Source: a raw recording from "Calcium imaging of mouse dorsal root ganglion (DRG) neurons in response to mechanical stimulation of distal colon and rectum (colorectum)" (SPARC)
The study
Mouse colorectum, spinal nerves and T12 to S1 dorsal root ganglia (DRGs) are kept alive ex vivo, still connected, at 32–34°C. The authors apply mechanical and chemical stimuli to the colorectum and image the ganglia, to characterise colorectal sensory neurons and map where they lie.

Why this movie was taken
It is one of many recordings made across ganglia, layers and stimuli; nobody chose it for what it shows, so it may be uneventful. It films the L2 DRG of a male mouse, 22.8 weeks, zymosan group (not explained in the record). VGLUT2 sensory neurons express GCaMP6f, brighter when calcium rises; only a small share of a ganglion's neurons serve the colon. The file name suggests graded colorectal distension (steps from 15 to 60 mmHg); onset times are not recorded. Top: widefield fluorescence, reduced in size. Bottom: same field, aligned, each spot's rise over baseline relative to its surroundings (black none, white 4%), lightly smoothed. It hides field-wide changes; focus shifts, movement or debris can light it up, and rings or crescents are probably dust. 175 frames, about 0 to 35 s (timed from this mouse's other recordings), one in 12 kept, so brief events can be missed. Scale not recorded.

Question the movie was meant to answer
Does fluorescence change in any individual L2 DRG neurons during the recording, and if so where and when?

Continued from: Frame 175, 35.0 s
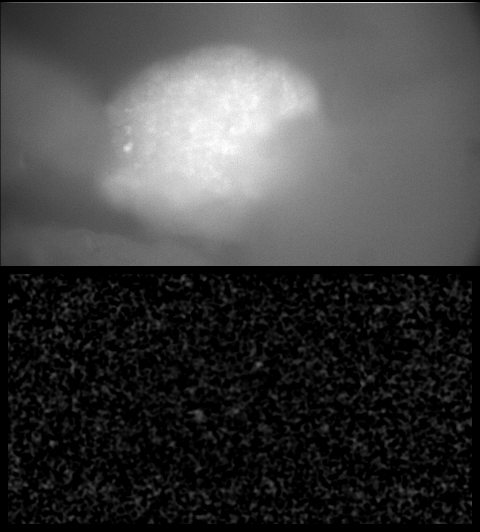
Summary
The L2 ganglion houses sensory somata whose axons link body tissues, possibly including the colorectum, to the spinal cord. Spikes reaching a soma open calcium channels. VGLUT2 neurons then brighten through GCaMP6f and dim as they clear the calcium.

Here five neurons fired sparsely and repeatedly while most gave no detectable response. The cell beside the bright edge soma burst from 3.0 to 16.9 s and again at 33.0 s. A neighbour nearer the margin was active from 10.9 to 17.1 s. An inner neuron fired at 7.0 s, strongly from 23.1 s with a peak at 24.5 s, and weakly at 31.8 s. A soft mid-ganglion neuron gave brief events at 4.4, 10.5, 11.9, probably 21.5, and 33.8 s. A neuron across the ganglion fired from about 14 to 19.5 s and from 31.6 s to the end.

The ganglion itself moved four times, from 6.8 to 10.7, 12.9 to 17.1, 19.1 to 23.7 and 25.5 to 30.2 s, each time further. In a related preparation distension was given as four 5 s steps from 15 to 60 mmHg [PMC6513768], so these displacements probably mark the steps. The neurons did not follow them.

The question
Yes, individual neurons change. The inner neuron and the neuron across the ganglion (31.6 to 35.0 s; faint at 19.1 s) are the clearest, at about 4% above baseline. The two marginal cells and the mid-ganglion cell are also convincing, because each repeats at one place while the tissue is still. The mid-ganglion spot, still present at 35.0 s, sits beside the dust edge seen at 0.0 s, but it flares and fades independently of it. In two other recordings of this ganglion, spots at the sites of the marginal cells and the mid-ganglion cell also fire. A single event at 9.9 s and a brief one in the cell nearer the margin at 28.2 s are probable. The large patches at 25.5 and 28.2 s are displaced dust and tissue borders.

The movie gives no case for a colonic response: 11 of 25 detected rises began during the displacements, which filled about half the recording, and two cells fired before the first. Skipped frames may hide brief bursts, and the pressure itself is unrecorded.

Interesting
1. The active neurons seem to discharge on their own schedules rather than with distension. Spontaneous firing, perhaps raised by zymosan, is my favoured reading; in an inflamed paw, ongoing activity seen in the ganglion was silenced by blocking the nerve [PMC11017743]. I am fairly sure of the repetition and of the poor match to the displacements, not of the cause. Recording without distension, before and after blocking the splanchnic nerve, with zymosan and control mice compared, would test it.

2. The largest displacement recruited almost nothing: one brief event in five seconds. Splanchnic colorectal cell bodies are described mainly from T10 to L1 [PMC12401814], so L2 may hold few, or its afferents may lie out of focus. The displacement is certain; that distension causes it is likely, since another distension recording of this ganglion moves on much the same schedule. Synchronised pressure and deeper imaging would settle both.

3. Response durations differ: the cell beside the edge and the mid-ganglion cell usually fade within about a second, whereas the inner neuron holds a plateau and takes about three seconds from its peak to clear. This could reflect different spike trains or different calcium handling. I am fairly sure of the difference. Patch recording during imaging, with matched evoked spike trains, would tell them apart.

